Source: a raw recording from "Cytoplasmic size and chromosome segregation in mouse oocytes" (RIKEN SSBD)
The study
The authors halve or double the cytoplasm of mouse oocytes, film controls alongside, and ask whether cytoplasmic volume affects the acentrosomal spindle and how chromosomes behave in meiosis I.

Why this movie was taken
It is one of many recordings made to compare oocytes of different cytoplasmic size. Whether this oocyte is halved, doubled or a control was not recorded, and nobody selected it for what it shows. Left panel: confocal fluorescence, a maximum projection of 11 planes 4 µm apart. Green (EGFP) is probably spindle microtubules and magenta (mCherry) probably chromosomes; both are inferred, as the archive names no markers. Right panel: transmitted light, middle plane only. The field is 53 µm wide (0.119 µm per original pixel). There are 162 frames about 5.17 min apart, from 0 to 831.9 min; the meiotic stage at time 0 is not recorded. 42 frames are missing and black. Whole-field jumps are probably the microscope re-centring. Images are smoothed, with gamma 0.8 and fixed contrast, so a weak channel may show mostly background; bleaching is uncorrected. Projection hides depth.

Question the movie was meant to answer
How do the green and magenta signals change in shape, arrangement and position over time in this oocyte, and do the chromosomes separate during the recording?

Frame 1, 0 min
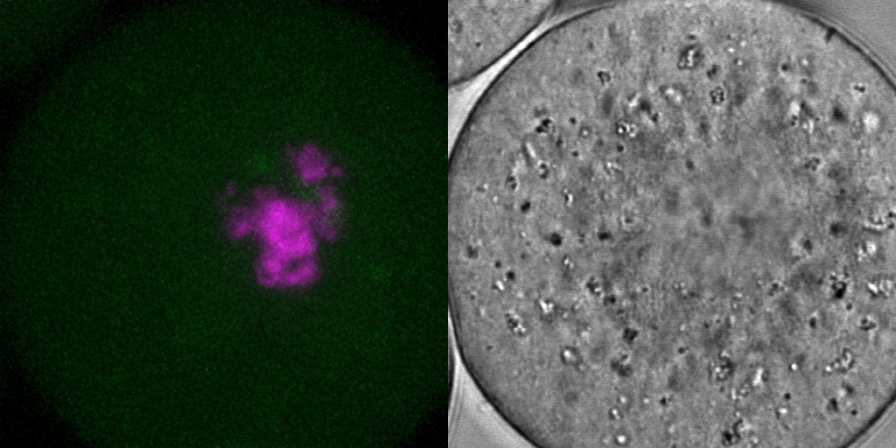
A mouse oocyte in meiosis I must separate 20 pairs of homologous chromosomes (bivalents) without centriole-bearing centrosomes. In normal oocytes, many acentriolar microtubule-organizing centres and chromosome-dependent signals build microtubules around the chromosomes once the nuclear envelope breaks down. Motors then sort this mass into a bipolar spindle over several hours, the bivalents align, and the spindle moves to the cortex so that anaphase leaves one chromosome set in a small polar body. The study asks how cytoplasmic volume, which supplies spindle material and dilutes nuclear factors, affects this process.

Here the chromosomes, the probable mCherry label, form an irregular, lumpy cluster about 15 µm across, with a few partly detached at its edge. They are condensed but neither aligned nor separated. The probable microtubule reporter is almost entirely diffuse in the cytoplasm, with at most faint enrichment beside the chromosomes, so no organized spindle is detectable. Transmitted light shows no nuclear outline or nucleolus, only a granule-poor region around the chromosomes. Together this suggests a stage soon after nuclear envelope breakdown, before substantial spindle assembly. The cell is about 59 µm across, whereas mouse oocytes are usually 70 to 80 µm [PMC4728387]. That is roughly half the usual volume and would fit a halved cell, but size alone does not prove the treatment.

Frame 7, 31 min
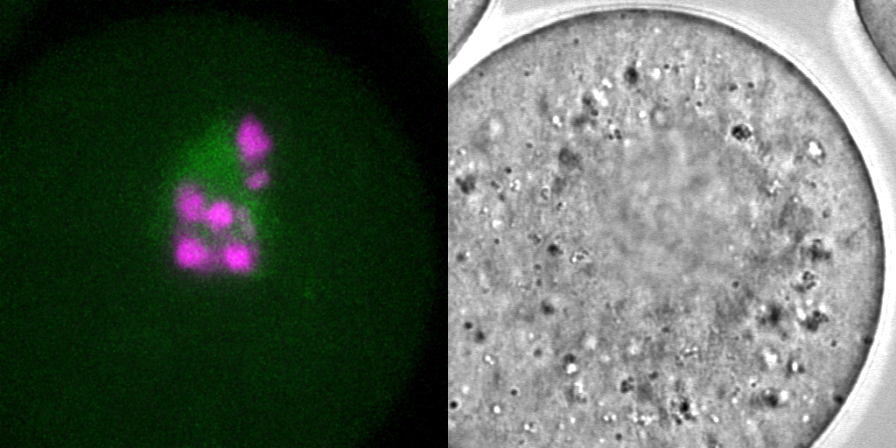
The oocyte is now building microtubules around its chromosomes, which supports the earlier reading that filming began soon after nuclear envelope breakdown. The faint microtubule patch beside the chromosomes strengthens by 10 min. By 21 to 31 min it has become a diffuse cloud that fills the space between the main group and the outlying chromosomes and flanks the main group. The cloud has no distinct poles, so this is a microtubule mass rather than a bipolar spindle, probably nucleated by acentriolar organizing centres and chromosome-dependent Ran signalling.

Over the same period the single lumpy chromosome mass splits, first into blocks and then into about six compact, brighter clumps. Six is too few for 20 separate bivalents, so several probably share or overlap in each clump. Continued condensation and pushing by the growing microtubules could both contribute; in other mouse oocytes, early microtubules drive chromosomes outward onto the surface of the mass. This is not anaphase, because no two sets move toward opposite poles.

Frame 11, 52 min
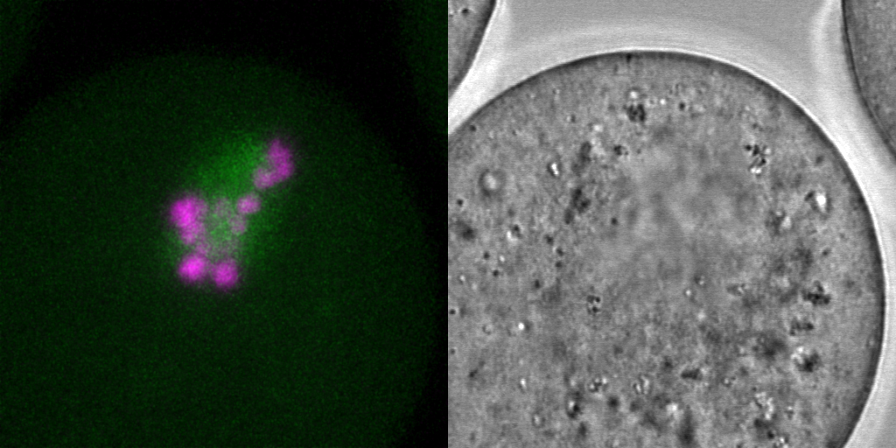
The chromosomes are being redistributed around the growing microtubule mass, consistent with early prometaphase. Between 31 and 52 min the main group opens: its brighter clumps move to the margin, leaving fainter chromosome signal and microtubule signal in the middle. The outlying group meanwhile spreads into a chain of smaller bodies linking back toward the main group. The result is a broken, open arc along the microtubule cloud. This resembles the early "prometaphase belt" described in other mouse oocytes, although a projection cannot show whether the chromosomes truly lie on the cloud's surface.

The microtubules probably drive this through growth and chromosome-arm motors such as kinesins, and the smaller bodies suggest that clustered bivalents are being pulled apart from one another. The whole array still spans about 20 µm, so its chromosomes are rearranging rather than dividing into two sets. The cloud is somewhat denser beside the outlying chain but has no opposed poles, so bipolar sorting has yet to become visible.

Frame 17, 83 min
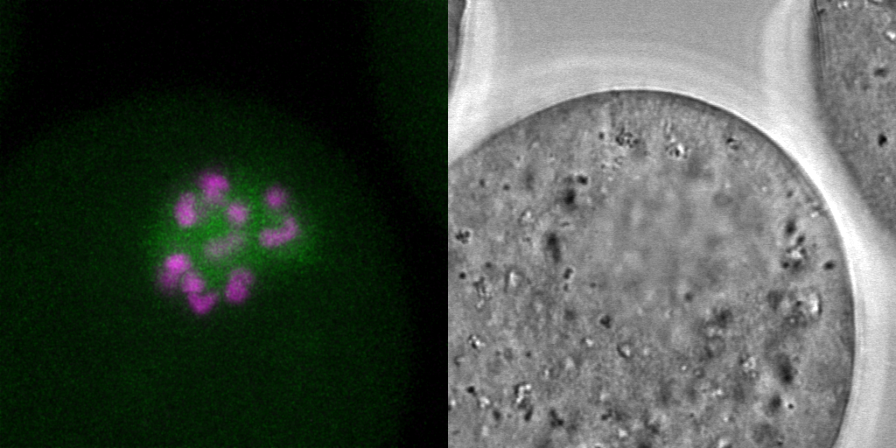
The oocyte is spreading its chromosomes around a microtubule mass that has become rounder and more even, which is further prometaphase rearrangement. The outlying group opens into separate bodies between 57 and 67 min, and the main group loosens over the same period. By 78 to 83 min the two have merged into one rough ring about 17 µm across, with microtubule signal between its members. About ten bodies are now resolved, dimmer than the earlier clumps. This supports the idea that clustered bivalents are being pulled apart, though some of the 20 must still overlap.

The ring strengthens the prometaphase-belt reading, but the fainter bodies inside it may lie on the near or far face of a ball of microtubules. Growing microtubules and motors on chromosome arms probably spread them. Faint microtubule signal now extends beyond the chromosomes on two roughly opposite sides, possibly an early sign of bipolar sorting, but no focused poles have formed. The array has become rounder without separating into two sets, so anaphase has not begun.

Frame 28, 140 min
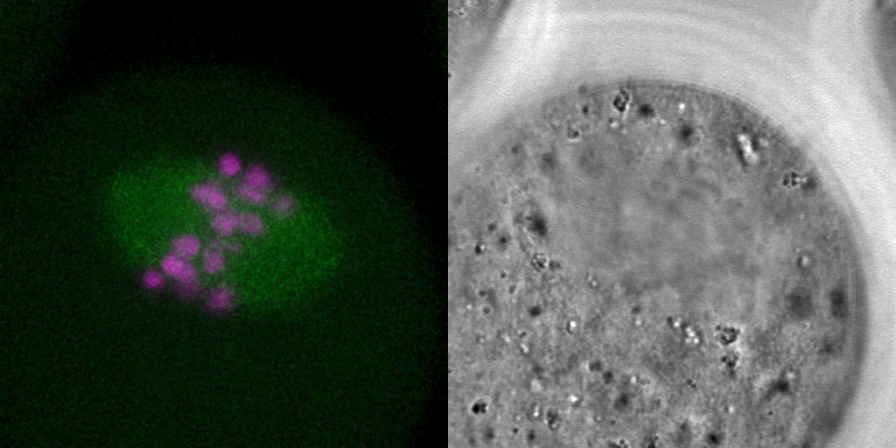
The oocyte has turned its microtubule mass into a bipolar spindle, and its bivalents are starting to gather at the equator. The mass is already slightly oval at 103 min, about 20 by 14 µm, with its long axis close to the one hinted at by 83 min. By 114 min it bulges clearly on two opposite sides along that axis, and by 140 min it is a barrel about 28 µm long with broad, unfocused ends. In other mouse oocytes, kinesin-5 sliding antiparallel microtubules apart drives this elongation [PMC12457643], which fits here.

The chromosomes lag behind. They remain an open ring through 119 min, then fill its centre by 129 min and form a loose, wide band across the spindle by 140 min, probably through arm motors and early kinetochore contacts. About 15 bodies are resolved, so individualization continues.

Because the spindle lengthened within the image plane, the earlier ring was probably not a belt seen squarely end-on; chromosomes spread over the ball or a tilted belt fits better. Alignment is incomplete, and no separation has occurred.

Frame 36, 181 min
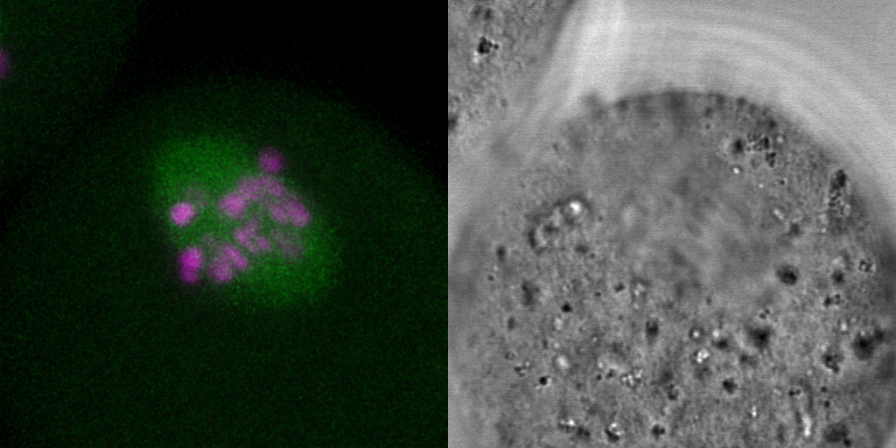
The oocyte is compacting its bipolar spindle while its bivalents keep searching for stable alignment, which is typical of the long prometaphase of mouse meiosis I. The spindle shortens from about 28 µm at 140 min to about 25 µm at 181 min with little change in width, so elongation has given way to contraction or tilt. Its microtubule signal grows denser, especially in the half nearer the upper cortex, but the summed signal stays about constant. This suggests that existing polymer is packed more tightly rather than that much is added.

Alignment does not progress steadily. The bivalents scatter across a wide zone at 155 min, gather into a tighter equatorial band at 165 min, then loosen again by 181 min, with two bright bodies displaced along one flank toward one pole. Unstable kinetochore attachments that are still being corrected could produce such excursions, although tilting of the spindle would also widen the band in projection.

The spindle axis turns by roughly 25°, bringing the upper end from about 12 to 6 µm from the cortex. The spindle's centre moves outward by only about 1.5 µm relative to the cell, so most of this approach comes from turning rather than migration. No two chromosome sets separate, so anaphase has not begun.

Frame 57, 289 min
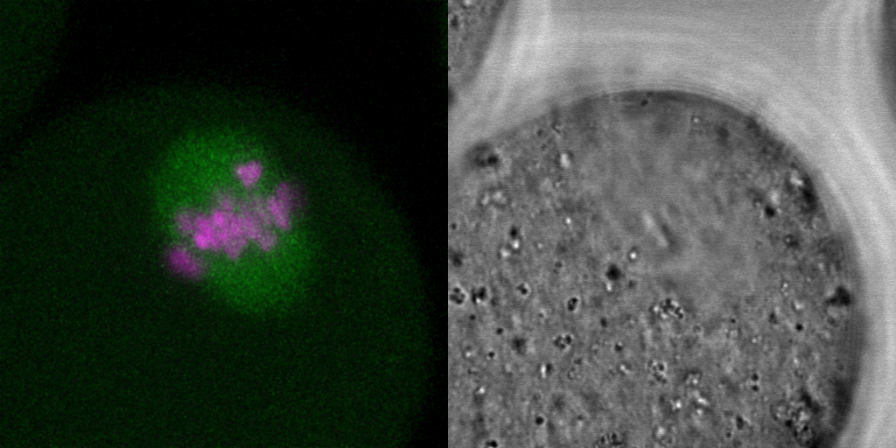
The oocyte is gathering its bivalents into a metaphase-like plate, though congression is incomplete. At 196 min they still form an open loop around the spindle middle, and at 238 min they remain spread along the axis. From 243 to 253 min they draw together, and by 289 min most form a band about 16 µm wide and roughly 7 µm thick. This fits growing numbers of stable, bioriented kinetochore attachments. Transmitted light supports it: streaks along the spindle axis from 238 min may be stretched bivalents or microtubule bundles.

One body stays off the plate toward the upper pole from 238 min onward, and another sits at the plate's outer edge, where microtubule signal is weak. If these are poorly attached bivalents, they could help maintain checkpoint signalling.

The spindle contracts further, to about 22 µm by 212 min, and is about 23 µm long at 289 min, with broad ends; tilt could contribute. Its centre has also moved outward, from about 12 to 14 µm from the middle of the cell since 181 min, and its upper side lies only about 4 to 6 µm from the cortex. This is consistent with slow migration toward the cortex, although rolling of the cell could change the projected offset. No chromosome sets separate.

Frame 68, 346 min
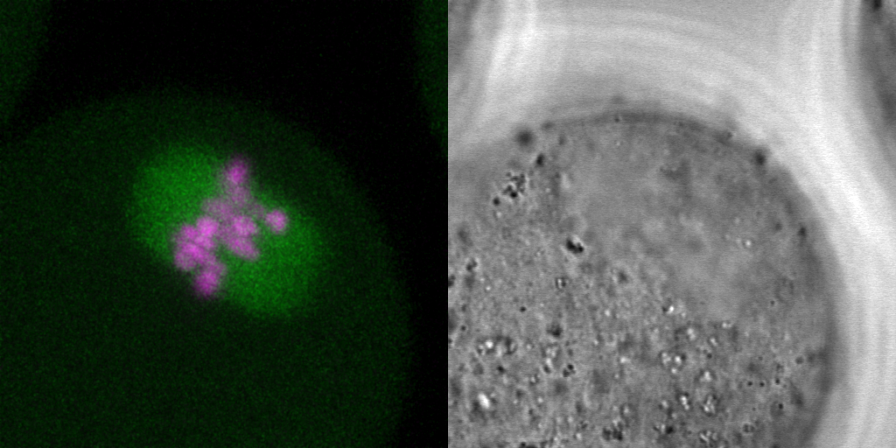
The oocyte turns its spindle so that it lies nearly parallel to the nearby cortex, without committing its chromosomes to anaphase. The axis swings by roughly 25°, mostly between 310 and 320 min, and the plate turns with it. A granule cluster keeps much the same place in the cell, so the spindle probably turns within the cytoplasm, perhaps moved by actin-based forces or flow. The upper end moves from about 6 to 9 µm from the cortex, so that both ends are about equally far from it, while the spindle's centre keeps its depth. This is reorientation rather than pole-first migration.

The spindle is about 24 µm long, little changed since 289 min. The plate absorbs the upper off-plate body by 320 min and is compact at 326 min. From 331 min another bivalent lies about 4 to 5 µm toward the lower pole, and it stands out most at 346 min. Alignment therefore remains unstable, consistent with continuing attachment correction. Granules thin out between spindle and cortex, and the axial streaks fade, though a shift in focal plane could cause both.

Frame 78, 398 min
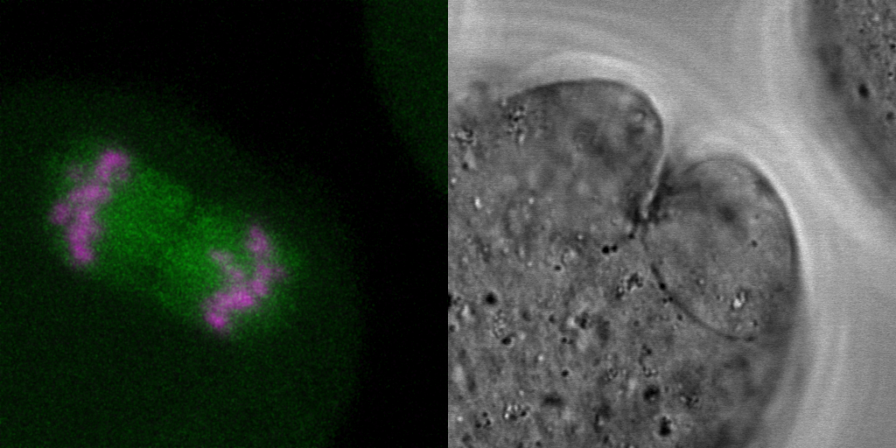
The oocyte has entered anaphase I and begun dividing, so its chromosomes do separate. The bivalent lying off the plate at 346 min is back by 357 min, but alignment stays unsettled: other bodies lie about 5 µm off the plate toward the upper pole at 362 and 377 min, before the plate is fairly compact at 382 min. By 398 min two chromosome sets of similar brightness lie about 20 µm apart near opposite spindle ends, with no chromosome visible between them. Such a fast, collective change fits checkpoint release, APC/C activation and separase cutting arm cohesin. Because the spindle also lengthens to over 30 µm, pole separation probably adds to movement toward the poles. One set is ragged, with a body trailing slightly, but exact segregation cannot be judged here.

A deep cleft cuts in from the nearby cortex opposite the spindle midzone, where microtubule signal dips. This suggests an actomyosin furrow positioned by the midzone. One set lies within a rounded lobe about 20 µm across, either a transient cortical bulge or the start of a large polar body. The spindle's nearly cortex-parallel position could explain the one-sided furrow: in other mouse oocytes, spindles that divide near the cortex without pointing at it are cut from the near side, and an unusually large polar body can result [PMC6168559].

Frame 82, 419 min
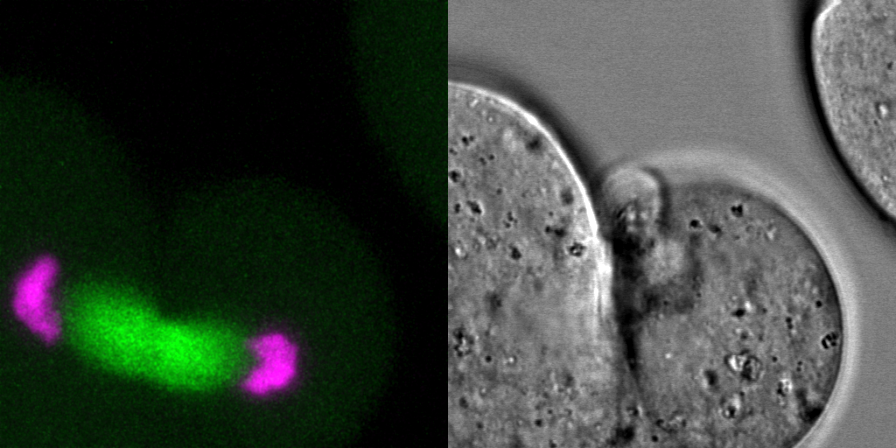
The oocyte is in late anaphase I, probably entering telophase: it is driving its chromosome sets farther apart and squeezing the spindle at its middle. The sets move from about 20 to 29 µm apart, fastest at first (about 5 µm in the first 5 min), and compact into dense masses. The trailing body has joined its set, and no chromosome is visible in the midzone, though this cannot confirm equal segregation.

The microtubules now lie almost entirely between the sets. Their array narrows from about 14 to 10 µm and the midzone dip largely fills in, suggesting antiparallel bundling, probably by PRC1 and kinesins. Both signals brighten, so a change in depth may exaggerate this.

The furrow blebs, then cuts between two large lobes and notches the spindle's cortical side, bending it. One set occupies a lobe up to about 34 µm across in projection, so the furrow is cutting off a large share of this small cell; cytokinesis is unfinished. The smaller lobe at 398 min was probably a transient cortical bulge, since the outline had rounded out by 403 min.

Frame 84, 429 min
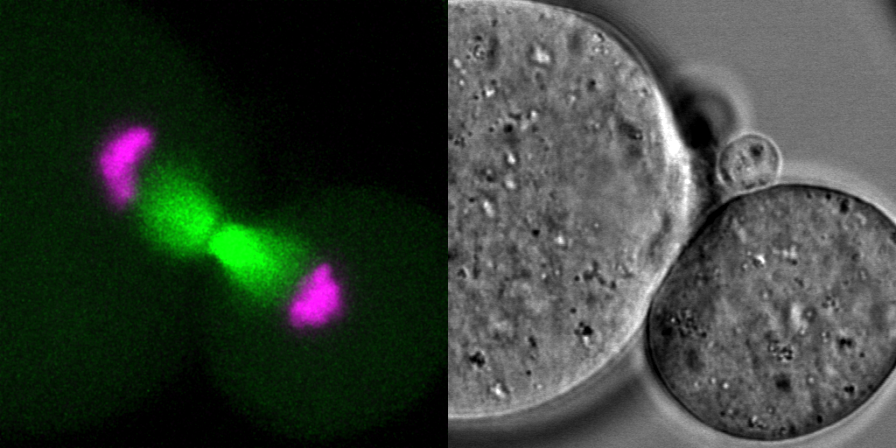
The oocyte is completing cytokinesis: its contractile ring has closed around the spindle midzone, while the chromosome sets have stopped moving apart. They stay about 28 to 29 µm apart, so spindle elongation has stalled and constriction now dominates. The furrow, one-sided at 419 min, pinches the spindle from both sides by 424 min, and by 429 min the waist has shrunk from about 8 to 4 µm and the array has straightened into an hourglass. This fits late telophase, with actomyosin compacting central-spindle microtubules into a developing midbody. The thin dim line across the waist may be the antiparallel overlap, where dense crosslinkers often exclude microtubule labels.

The chromosome sets remain compact, with no visible chromosome bridge. The smaller lobe has rounded to about 30 µm across, beside a remaining cell roughly 54 µm wide. That is just over half the oocyte's starting diameter, against about 42% in control mouse oocytes, where more than half counts as a large polar body [PMC7341875]. It is thus large for this cell rather than necessarily large in absolute size. Two small spheres at the furrow are probably blebs or cytoplasmic fragments. Microtubules still connect the lobes, so abscission is not shown.

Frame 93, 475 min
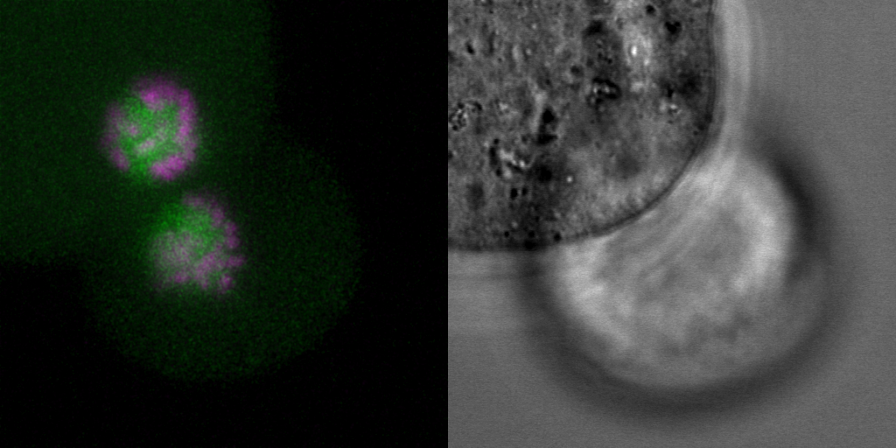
The oocyte leaves meiosis I and goes almost directly into meiosis II, rebuilding microtubules around both chromosome sets. Through 460 min the sets stay about 28 to 29 µm apart while the waist thins to roughly 1 to 2 µm and the central spindle fades, consistent with midbody maturation and disassembly. By 455 to 460 min the sets are loosening, and the oocyte's set spreads back toward its spindle.

By 475 min the bridge is no longer visible, and each lobe holds a ball about 11 µm across, with microtubules inside and distinct chromosomes around it. This resembles early prometaphase and suggests renewed CDK1 activity without interphase; no nuclear outline appears. In normal meiosis, these chromosomes are sister-chromatid pairs still joined at their centromeres.

The large polar body assembles its ball too, so it probably received enough cytoplasm and maternal factors. The balls' closer spacing, about 15 µm, may partly reflect rolling in depth, since that lobe is now out of focus. Abscission remains unproven.

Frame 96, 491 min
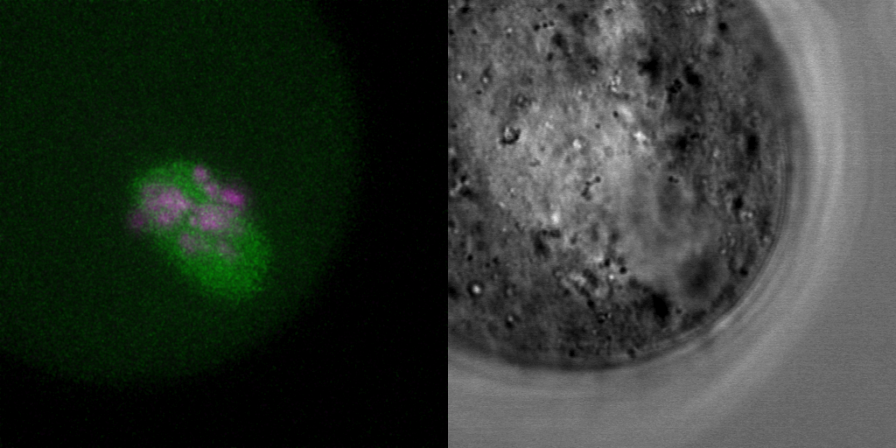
The oocyte is turning its new microtubule ball into an elongated meiosis II spindle, with chromosomes not yet aligned. The ball is still nearly round at 481 min, with chromosomes around and across it. By 491 min the microtubules form an ellipse roughly 19 µm long and 10 µm wide, lying in the granular cytoplasm and partly matching a granule-poor zone. This fits motor-driven bipolar sorting, apparently faster than in meiosis I. However, the cell is rolling, so an axis that was already lengthening, seen end-on, may simply have turned into view.

The chromosomes, seen as several clumps, occupy mostly the half farther from the nearby cortex, leaving the cortical half nearly bare. They probably lag behind pole formation, as in meiosis I. There is no plate and no separation.

The polar body's ball is faint beside the oocyte's at 481 min and no longer distinguishable at 491 min, probably because it has rolled out of the imaged depth. Overlap between the two arrays could exaggerate the asymmetry, although the bare half shows little chromosome signal. Abscission is still unresolved.

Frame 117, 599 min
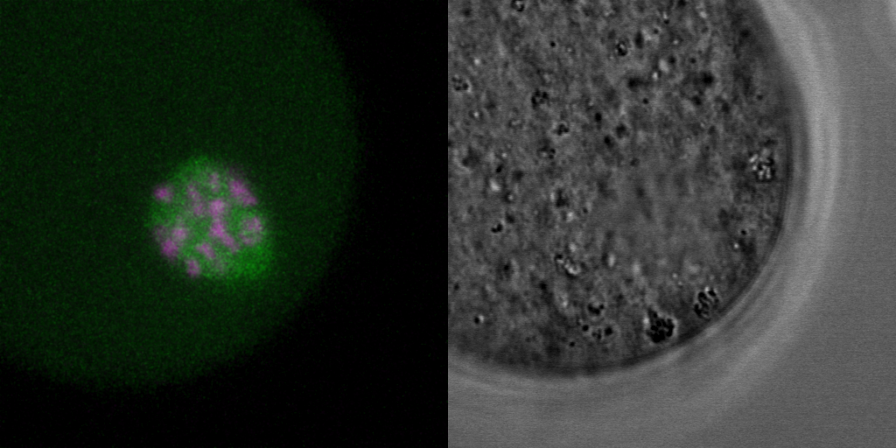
The oocyte is spreading its chromosomes across the meiosis II spindle, and the best reading is a metaphase-like plate seen obliquely or nearly end-on. The microtubule array goes from an ellipse to a rounder outline about 15 µm across by 527 min, and stays similar to 599 min. Its clumped chromosomes resolve into roughly 15 short rods across a disc about 13 µm wide, with microtubules projecting past it toward the cortex. The cell was still rolling until about 527 min, so this rounding probably reflects spindle tilt rather than collapse. A prometaphase ball remains possible, because projection hides depth.

The bare half at 491 min may therefore have been a half-spindle beyond a tilted chromosome array, rather than evidence that chromosomes lagged.

Individual chromosomes shift, but no two sets separate. The steady footprint would suit the onset of metaphase II arrest, in which Emi2 restrains APC/C, though prolonged alignment could look similar. Faint chromosome signal, probably the polar body's, reappears about 19 µm from the spindle at 496 min, on the far side from the cortex. It lies about 30 µm away at 506 min and leaves view by about 517 min, which fits the polar body being carried across the oocyte by the same rolling.

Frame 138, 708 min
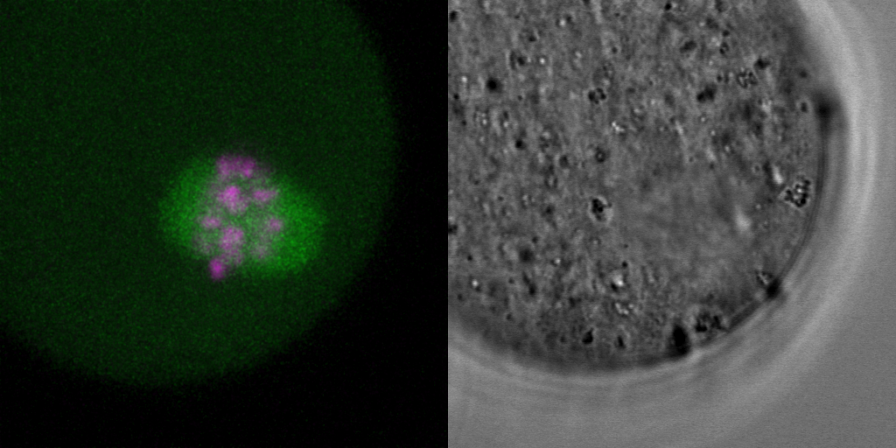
The oocyte now shows a clearly bipolar meiosis II spindle, with its chromosomes gathered between two half-spindles. This supports the 599 min reading of a tilted plate and weakens the prometaphase-ball alternative. By 651 min microtubules project beyond the chromosomes on both sides, and from 672 min the array is about 20 µm long with broad ends. The chromosomes narrow from a disc to an oblique band, about 15 µm wide and 10 µm thick at 708 min. The spindle has probably tilted toward the image plane, as granule clusters shift too, though some real elongation is possible.

The axis also turns by roughly 25° between 672 and 708 min, carrying the chromosomes with it. The band remains loose, from residual tilt or incomplete congression, and chromosomes at its ends protrude past the microtubules. The nearer pole stays about 6 µm from the cortex. No sets separate, consistent with approaching or holding metaphase II arrest, though neither full alignment nor Emi2 activity is shown.

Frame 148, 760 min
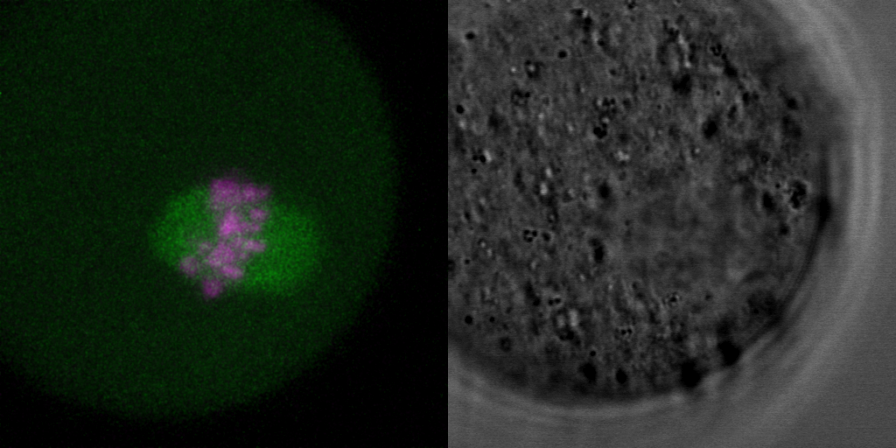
The oocyte is gathering its meiosis II chromosomes into a tighter plate while its bipolar spindle persists, which strengthens the metaphase reading. The loose, roughly 10 µm band at 708 min narrows to about 7 µm by 739 min, then widens partly again to about 9 µm by 760 min, leaving two broad half-spindles almost free of chromosomes. Because the spindle remains about 20 µm long, real congression probably contributes, although changing granule patterns mean that tilt could explain part of the narrowing and the later widening.

One faint chromosome lies about 7 µm from the plate's centre in the cortical half-spindle at 718 and 723 min, then is no longer separate by 734 min. Its return fits attachment correction followed by congression, though overlap in projection could hide it.

The plate remains ragged, with chromosomes protruding past the microtubules at its ends. The nearer pole stays roughly 6 to 7 µm from the cortex, and no sister sets separate. This fits metaphase II arrest, probably sustained by Emi2, but the movie cannot yet distinguish arrest from a slow metaphase.

